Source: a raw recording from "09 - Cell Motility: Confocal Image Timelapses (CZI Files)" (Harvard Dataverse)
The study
Live cells with a constitutive red reporter were imaged hourly in hydrogels (3D culture inferred) to track motility. There are three conditions, Control, Stiff and CondMed (inferred: untreated, gel stiffening, conditioned medium), each with three gels and three fields per gel, in four sessions. Species, cell type and gel composition are not stated.

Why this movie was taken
It is one routine recording of the set: Stiff, gel 3, field 1, not chosen for what it shows. Confocal, 10x/0.30; one 639 µm field in two panels. Left (grey): red reporter, maximum projection of 27 planes (nominal step 5.67 µm). Right: same signal in red over brightfield (middle plane only), which the authors used to track gel drift. 9 frames, 1 h apart, labelled hours 37-45 (file clocks suggest about 2 h later); hour 0 and treatment timing are undefined. Contrast is fixed per movie; the brightest parts saturate. Drift in xy and focus is uncorrected: motion shared by the whole field is gel or stage drift, and cells can brighten or fade by crossing the imaged depth. Brightfield also shows objects outside that depth, so lack of red does not mean lack of reporter. Any large round outlines are unidentified.

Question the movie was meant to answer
Do reporter-carrying cells in a stiffened gel move or change shape over these hours, once motion of the whole field is allowed for?

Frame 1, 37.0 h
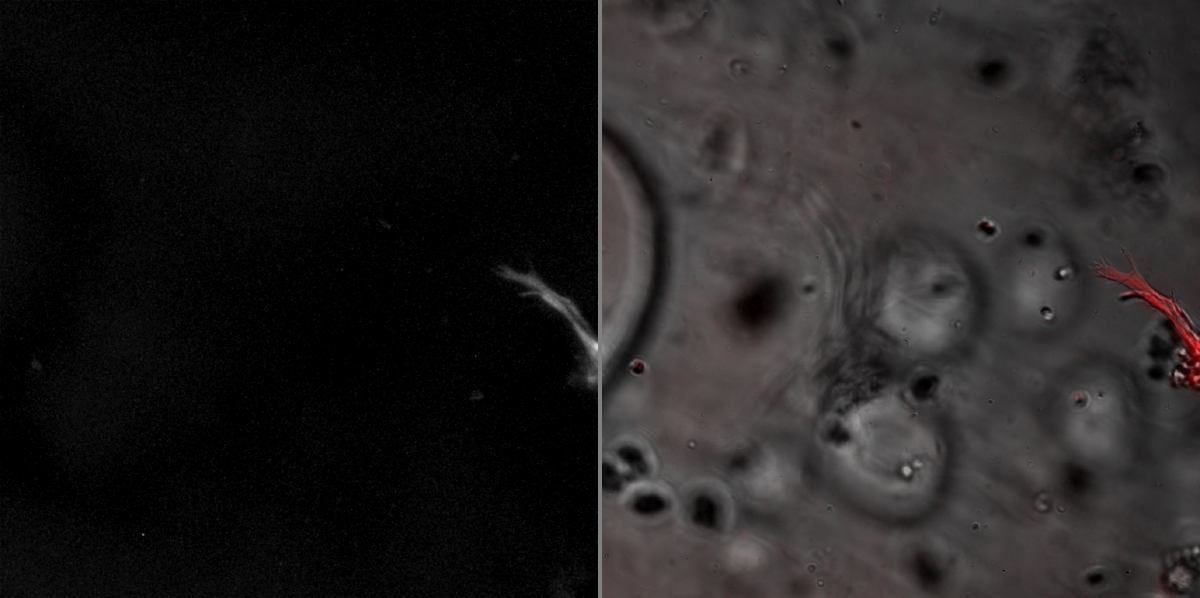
The system is a population of live cells embedded in a hydrogel, probably as a 3D culture, each making a red reporter continuously, so the signal shows cell body and shape rather than a change in activity. In other 3D matrices, a cell moves by pushing out actin-rich protrusions, gripping the matrix and pulling its body forward with myosin, and it must squeeze through or degrade a mesh that confines it. Stiffening can strengthen grip and tension but also tighten confinement, so it may favour spreading or stall movement; in one synthetic gel, degradability set how fast cells spread and stiffness set their final spread area (PMC9036035). The hourly series asks which happens here.

At 37 h one reporter-bright structure dominates: an elongated, polarised cell, or a few aligned cells, reaching roughly 130 µm into the gel from a granular cluster cut off by the field edge. Its far end splits into fine, finger-like branches, so it has already spread and anchored or is probing the matrix; one frame cannot say whether it is advancing or retracting. The clustered rounded bodies at its base could be cells or debris. Elsewhere, small round bodies show little or no reporter and may be rounded cells, dead cells or debris, some perhaps outside the imaged depth. The large round outlines remain unidentified. Because they look blurred and may lie at another depth, small sharp bodies are the safer reference for gel drift.

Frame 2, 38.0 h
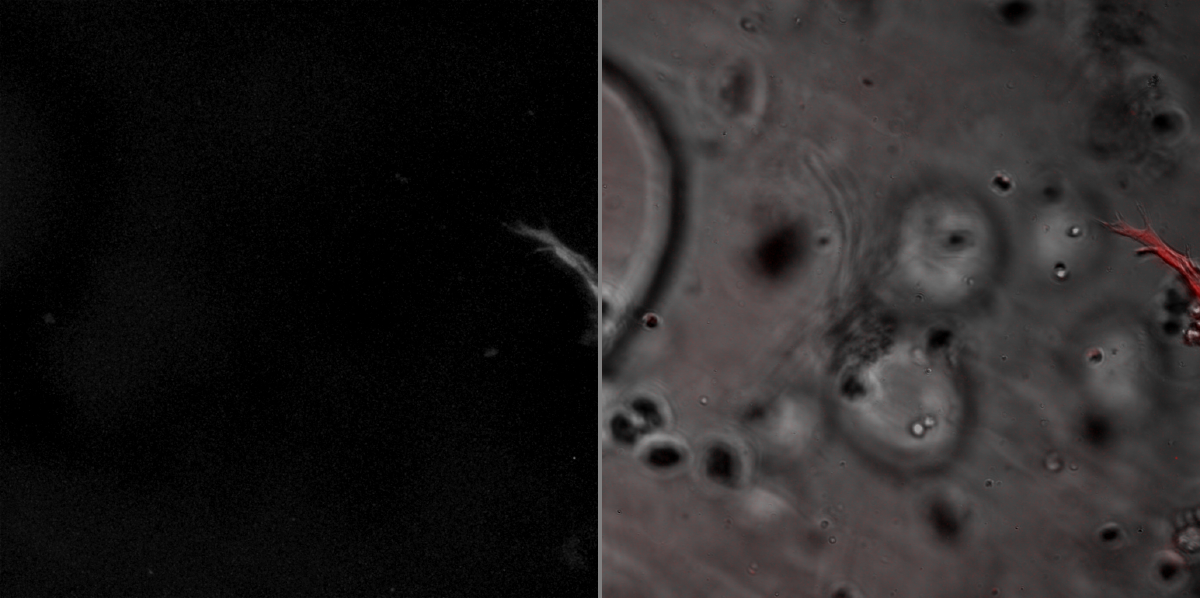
The elongated reporter cell, or chain of cells, remains spread and polarised and is probably reworking its protrusive tip while its body holds position. Almost all the apparent travel this hour is passive: the small sharp bodies shift together by roughly 50 µm, so gel or stage drift carried them. Blurred bodies and a large outline go up to 10 µm farther, so they are a poorer reference for the cell.

Measured against the cell's own shaft, a thin straight process at the tip reaches about 8 µm farther from the base in brightfield, and the finger-like branches fork differently. This fits actin-driven probing, with some branches extending as others shorten or swing. However, the new reach carries little reporter, and a focus change could also alter which fine tips are visible. The shaft keeps its direction and drift has pushed more of the base out of the field, so neither retraction nor translocation can be inferred.

The sharp rounded bodies keep their spacing to within a few micrometres and keep their shape, showing no detectable migration or spreading; whether they are alive or confined by the gel remains unknown.

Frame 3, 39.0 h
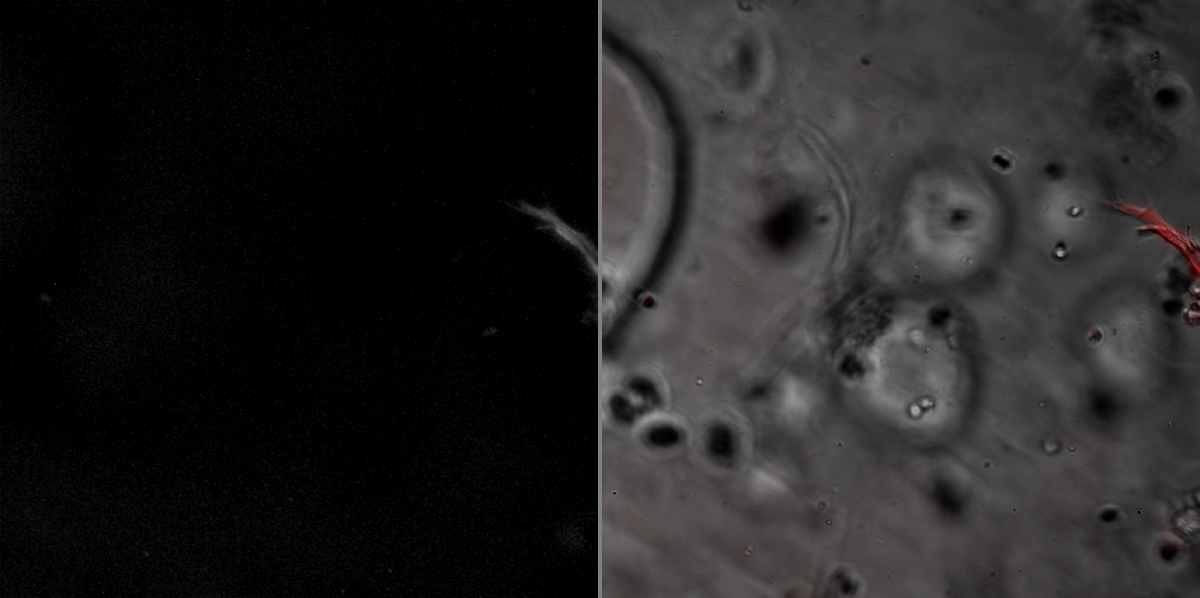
The reporter cell, or chain of cells, holds its position and stays elongated, and its tip shows no secure change. The small sharp bodies shift together by about 20 µm, less than half the previous hour's drift, and the shaft and its side branch move with them; blurred bodies and a large outline slide another 5-7 µm sideways, probably because they lie at another depth.

The finest leading process carries less visible reporter and so seems to end a few micrometres nearer the base, but in brightfield it still reaches the same distance beyond the shaft. The protrusion therefore probably has not withdrawn. The whole shaft also dims by about 15%, and reporter in other fields of this recording session, control gels included, dims over the same hour. A fall in illumination or detection would hide the thinnest processes first. The shaft's unchanged direction suggests a stably anchored body, although its base is cut off by the field edge.

The rounded bodies, including the close pair inside one large outline, do not spread and the pair stays together; that fits confined, quiescent or dead cells, or debris.

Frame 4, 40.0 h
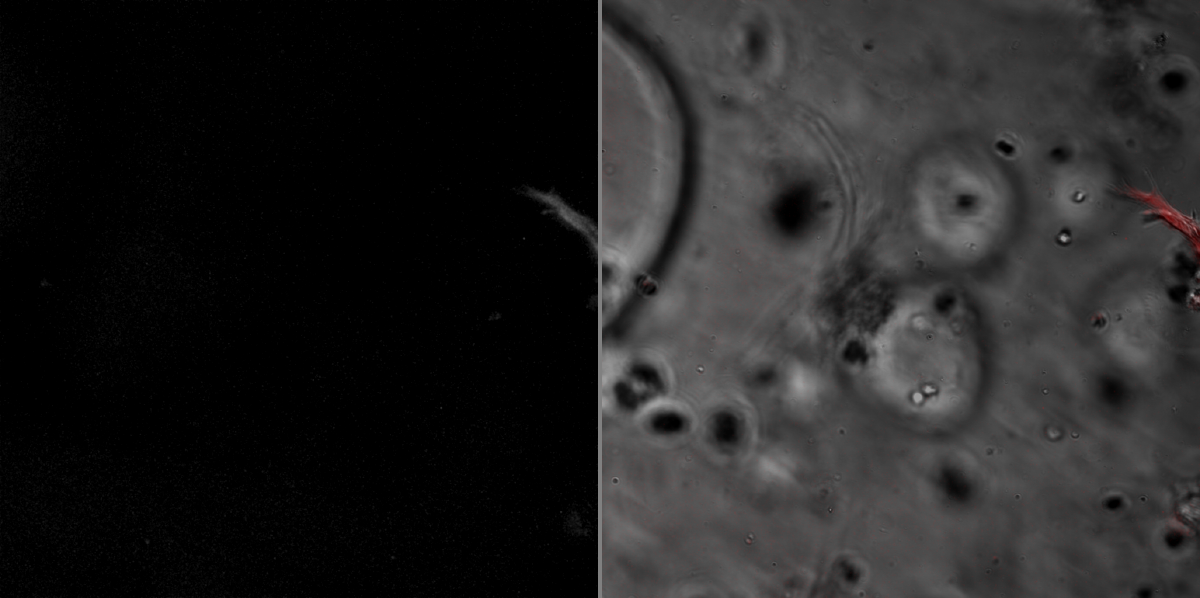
The reporter cell, or chain of cells, still holds its body in place, and its leading process probably keeps its length although its reporter fades. The sharp rounded bodies shift together by about 15 µm, and the side-branch fork and shaft move with them; blurred bodies again slide some 5 µm farther sideways. The reporter in the thin tip ends several micrometres nearer the base, the same direction as last hour. In brightfield, however, the main tip, the upper finger and the lower side branch are all still present and reach about as far, with the upper two softening as they leave focus.

The shaft dims by nearly another fifth, as reporter does in other fields of the session, including control gels. Fading light plus a small focus change therefore explains the apparent shortening better than loss of tip adhesion or actin disassembly.

The faint reporter-positive body nearby moves only with the gel and also dims, showing no detectable migration. The close pair inside the large outline also keeps its spacing. The gel therefore seems to carry these bodies passively, but their stillness cannot be attributed to stiffening.

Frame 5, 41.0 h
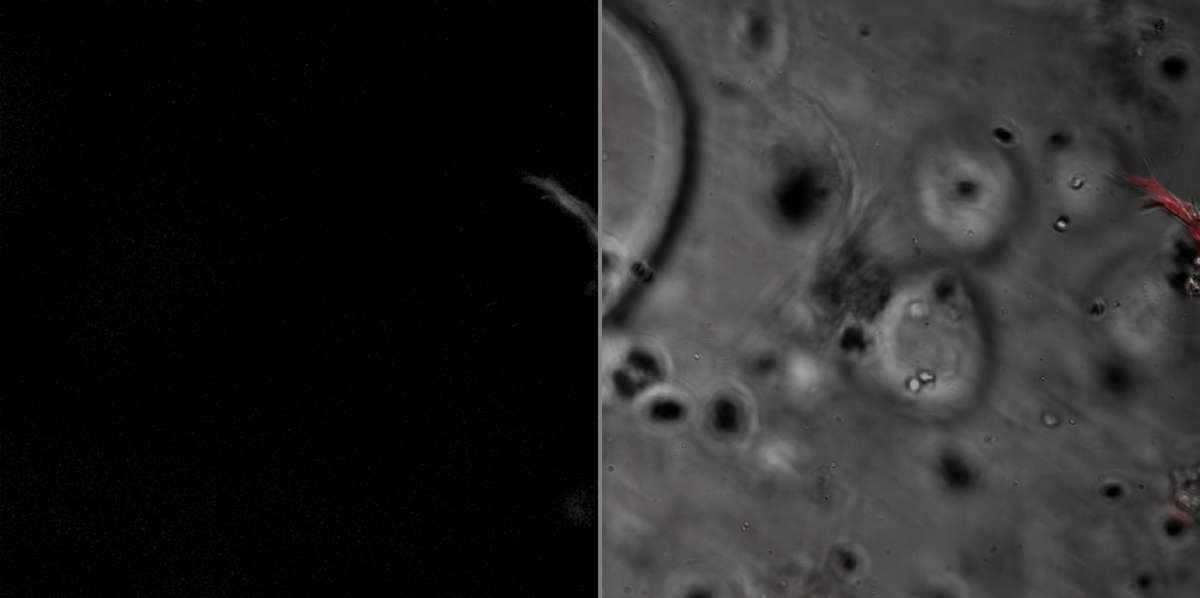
The reporter cell, or chain of cells, remains elongated and anchored, and nothing this hour shows true retraction of its tip. The sharp small bodies shift together by about 14 µm and the shaft moves with them, while blurred bodies slide about 6 µm farther sideways. Fine tip reporter is faint, but in brightfield the main tip and upper finger still extend beyond it, blurred, and the lower side branch stays sharp. The cell therefore still has its branches, and focus and dim reporter together hide their ends.

Two small, faint reporter-positive bodies elsewhere, one near the shaft and one beside the large outline, have almost lost their signal, although brightfield still shows both in their expected places. They fade far more than the shaft, which dims by only about 5%, so the session-wide dimming is not the whole cause. The one near the shaft also changes its focus appearance, so it is probably leaving the imaged depth; reporter loss from a dying cell is also possible. A larger faint body at the field edge does the opposite and brightens, which also speaks against uniform bleaching. The close pair keeps its spacing, so no migration is detectable.

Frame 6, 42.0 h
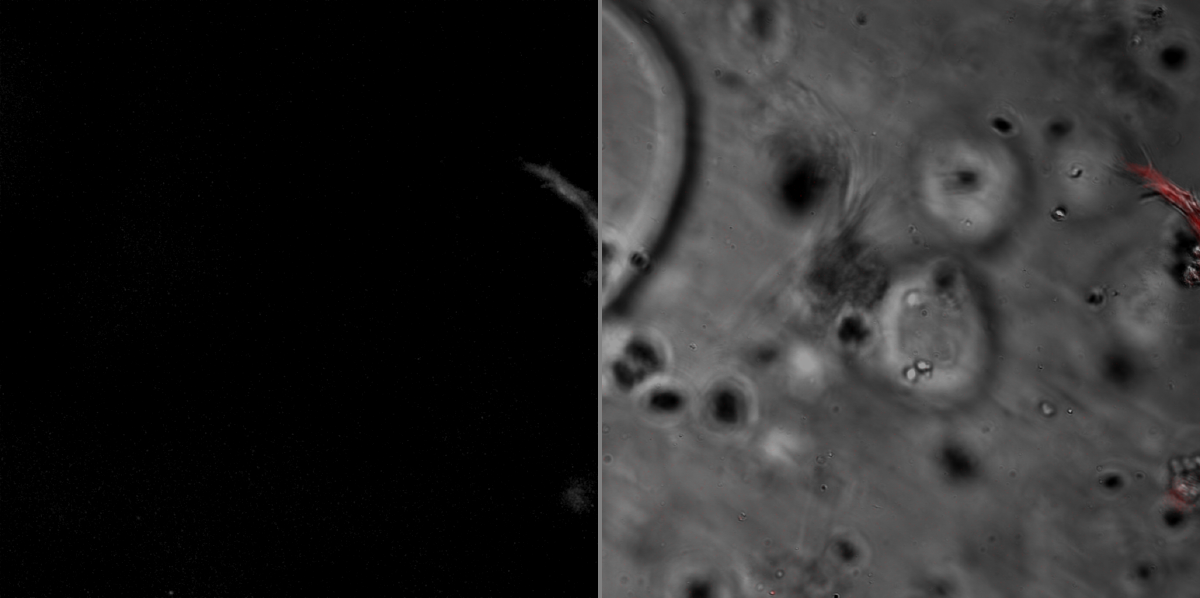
The reporter cell, or chain of cells, still holds its anchored, elongated shape, and its tip shows no withdrawal. The sharp rounded bodies shift together by about 11 µm, continuing the slowing gel or stage drift, and the shaft moves with them. The reporter tip ends within about 3 µm of its expected place, and the branches beyond it remain visible in brightfield. Adhesion balancing myosin tension would keep the protrusion at this length.

The second reporter-positive body, near the same field edge, brightens by about 60% while the main shaft dims slightly. It is probably coming into the imaged depth, although more reporter per cell cannot be excluded. Meanwhile the two small bodies that were fading are now almost dark. Opposite changes in different bodies fit a shift in depth better than bleaching.

Fine streaks beside the granular dark patch sharpen while a neighbouring body gains a halo, so a small focus change is likely. These streaks could be gel strands or unlabelled spread cells, but their sharpening is not evidence of matrix remodelling. The close pair keeps its spacing, with no migration detectable.

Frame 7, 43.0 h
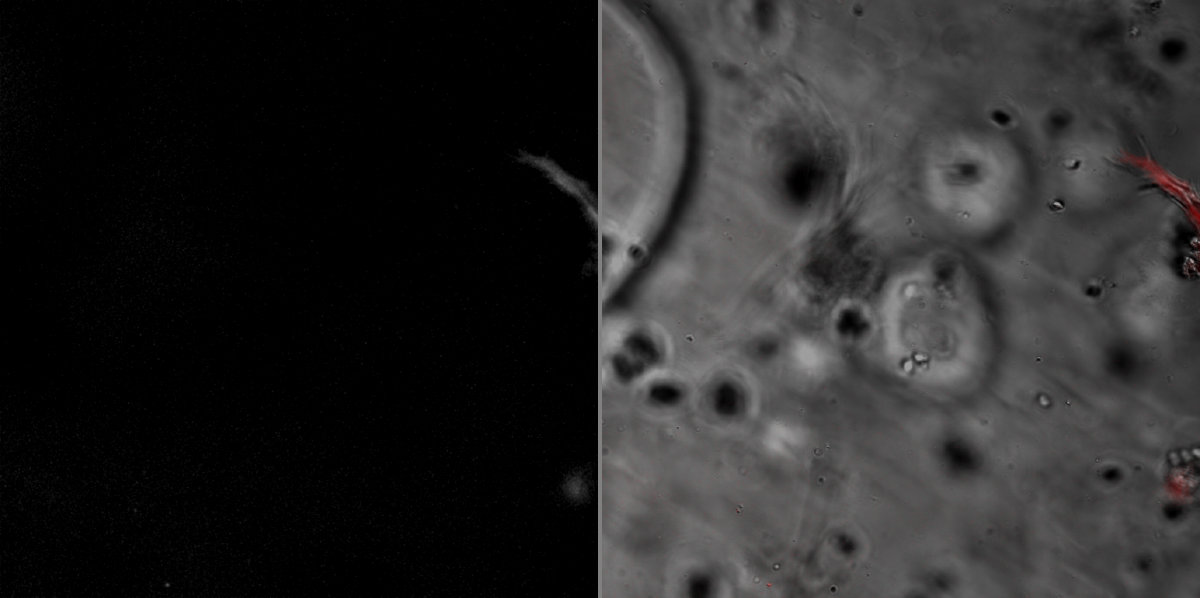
The reporter cell, or chain of cells, keeps its elongated, anchored form, and its leading process shows no withdrawal. The small sharp bodies shift together by only about 8 µm, so the passive drift is still slowing, and the shaft follows them. Beyond that shift, the reporter tip lies some 2-5 µm farther from the base. Resumed actin-driven probing could explain this, but the shaft brightens too, as reporter does in control fields at this hour, so better visibility is enough.

The second reporter-positive body, near the same field edge, has about doubled in brightness in place, far more than the shaft. It is probably moving into the imaged depth; increased reporter is possible but untested. The small bodies that lost their signal earlier have not regained it.

The granular patch and its streaks change slightly in outline, and the texture inside it slides a few micrometres relative to the dark body beside it. They may belong to an unlabelled spread cell that is remodelling, but the neighbouring body's halo has also sharpened, so focus or uneven drift could account for this. The close pair keeps its spacing; no migration is detectable.

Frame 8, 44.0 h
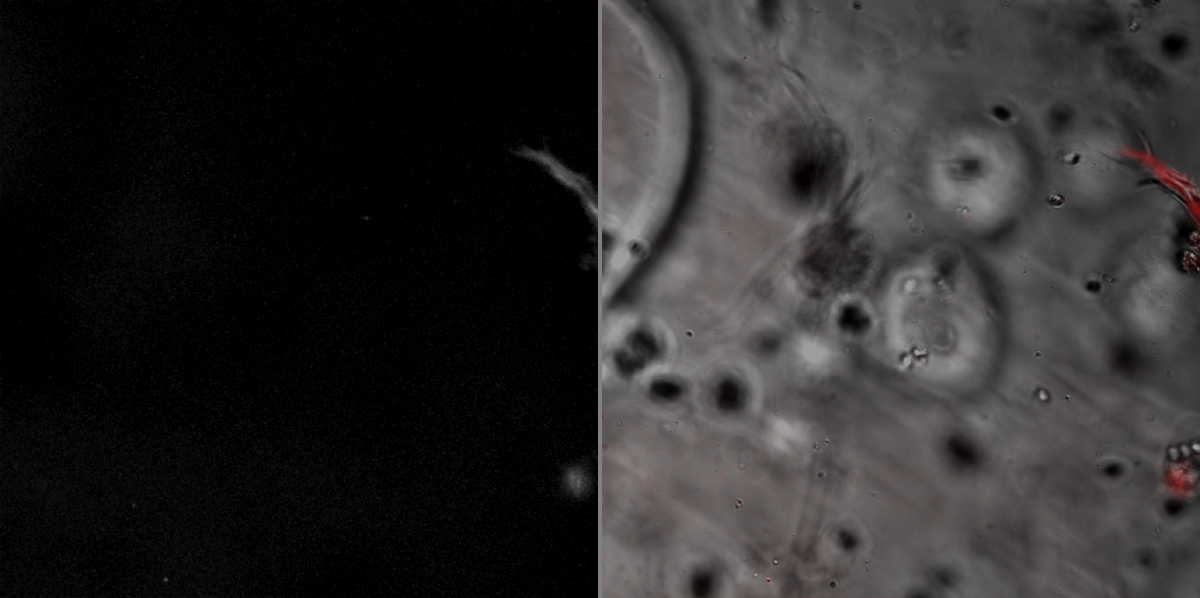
The reporter cell, or chain of cells, stays elongated and anchored, with no translocation and no clear change in its protrusion. The gel's passive drift has slowed again, to about 5 µm, and the shaft follows it. Any remaining tip advance is under 5 µm. Sharp and blurred bodies differ in shift by a few micrometres, so an advance that small is not secure. A grip balanced against contractile tension would explain the steady shape.

The second reporter-positive body brightens again, by about 75%, without moving through the gel. The shaft gains about a fifth and the reporter background rises, but both also rise in control fields, so that part reflects illumination or detection; the body's extra gain probably comes from a change in depth.

The granular patch changes beyond drift: it looks rounder and more compact, its margin beside the large outline appears drawn in, and its streaks are sharper. An unlabelled cell contracting could do this, but so could focus. The close pair stays together but now shows extra small lobes; blebbing or fragmentation could make these, as could focus, since nearby bodies change in appearance too. No rounded body spreads or detectably migrates.

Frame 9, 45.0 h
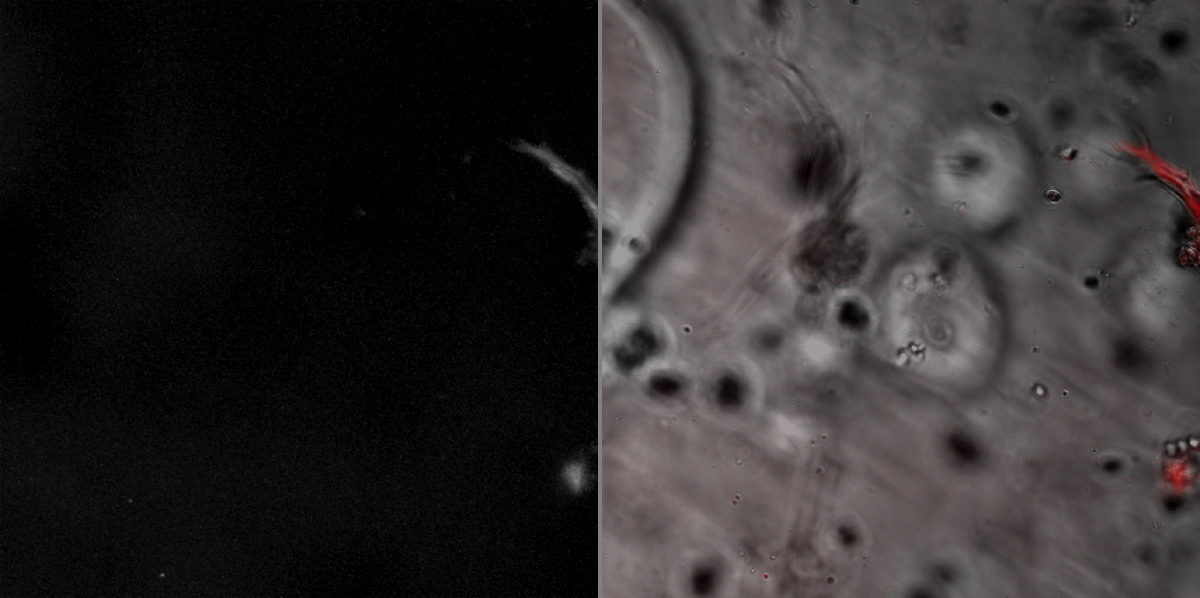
The reporter cell, or chain of cells, ends the series still elongated and anchored, with no translocation detectable. The gel carries everything sharp another 5 µm or so, and the shaft follows; its tip lies at most about 3 µm from where that shift would put it, too little to call protrusion. Brightfield still shows its main tip, upper finger and lower side branch, so it has kept its splayed form. A steady balance between adhesion and contractile tension would fit, but was not measured.

The second reporter-positive body is again brighter, by about 70%, and more sharply outlined without moving through the gel, so it is probably coming into the imaged depth rather than making more reporter. One of the small bodies beside the main tip also becomes faintly reporter-positive, which fits the same depth change. The granular patch now has a crisp, rounded edge, and a small round body beneath it, already faint before, is clearer, as are nearby streaks. This shared sharpening makes focus a better explanation than the contraction suggested at 44 h. The patch could be a cell cluster, but its identity is unknown. The close pair is now more lobed, which cannot be told from blebbing or focus.

Across these hours, movement is almost all passive, with only small, insecure tip changes. One field cannot show that stiffening caused this.

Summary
Reporter-labelled cells in a gel, probably in 3D, can move only by extending actin-rich protrusions, gripping the matrix and pulling the body through a confining mesh. Here one elongated cell, or chain of cells, stays spread and polarised from 37 to 45 h, its base cut off by the field edge. A thin tip process reaches about 8 µm farther at 38 h. From 39 to 42 h the reporter tip seems to shorten by about 10 µm, then partly returns, but brightfield shows its main tip, upper finger and lower side branch at every hour. The shaft's signal falls to roughly half by 42 h and mostly recovers by 45 h. Reporter background falls and recovers likewise in two other stiff and two control fields, so illumination or detection, plus focus, explains most of the apparent shortening.

A second reporter-positive body brightens steadily after 39-40 h, about fifteenfold relative to the shaft by 45 h, probably by entering the imaged depth. Two small bodies fade by 41-42 h and do not recover.

Passive drift carries sharp small bodies about 125 µm, slowing from about 50 to 5 µm per hour. Blurred bodies and a large outline travel roughly 10-60 µm farther sideways over the series.

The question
The movie answers partly. The main reporter cell shows no convincing translocation: its tip and visible shaft stay within about 10 µm of the nearest sharp bodies, and objects differ in drift by more than this. Its shape is also largely kept. The splayed fingers seem to give way to a narrower reporter tip, but the same fingers are still present in brightfield at 45 h, so retraction is not supported. Real retraction is detectable in this recording: in one control field (gel 3, field 2) a reporter cell shortens a long process by about 50 µm by 42 h, in both reporter and brightfield, and it stays short after the signal recovers. That contrast is one cell against one cell, and with a cropped base an effect of stiffening cannot be judged.

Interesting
1. The unlabelled granular patch's outline shifts roughly 30-40 µm sideways relative to the dark body beside it, fairly steadily from 37 to 45 h, and ends rounded. Its internal texture moves about 10-30 µm, more on one side than the other, and up to about 17 µm of that matches drift differences among other sharp bodies. A migrating or contracting cell cluster could do this, as could uneven drift and focus passing through its depth. Confidence is moderate for displacement, low for migration. Test with a membrane or nuclear dye, brightfield z-stacks and embedded beads.

2. Blurred and sharp bodies drift apart by a steady 4-7 µm per hour while the shared drift slows about tenfold, so the two probably have different causes. The gel may shear, swell or relax across its depth, which would load embedded cells; optical displacement with defocus is an alternative. Confidence is moderate. Track beads at several depths in cell-free and control gels.

3. Both main reporter-positive structures adjoin clusters of rounded bodies, clear at 37 and 45 h. Cells may be spreading out of aggregates, or these may be blebs or debris from dying neighbours. The brightening of the second structure could be depth or more reporter. Confidence is low. Test with nuclear and viability dyes and deeper z-stacks, recording from encapsulation.

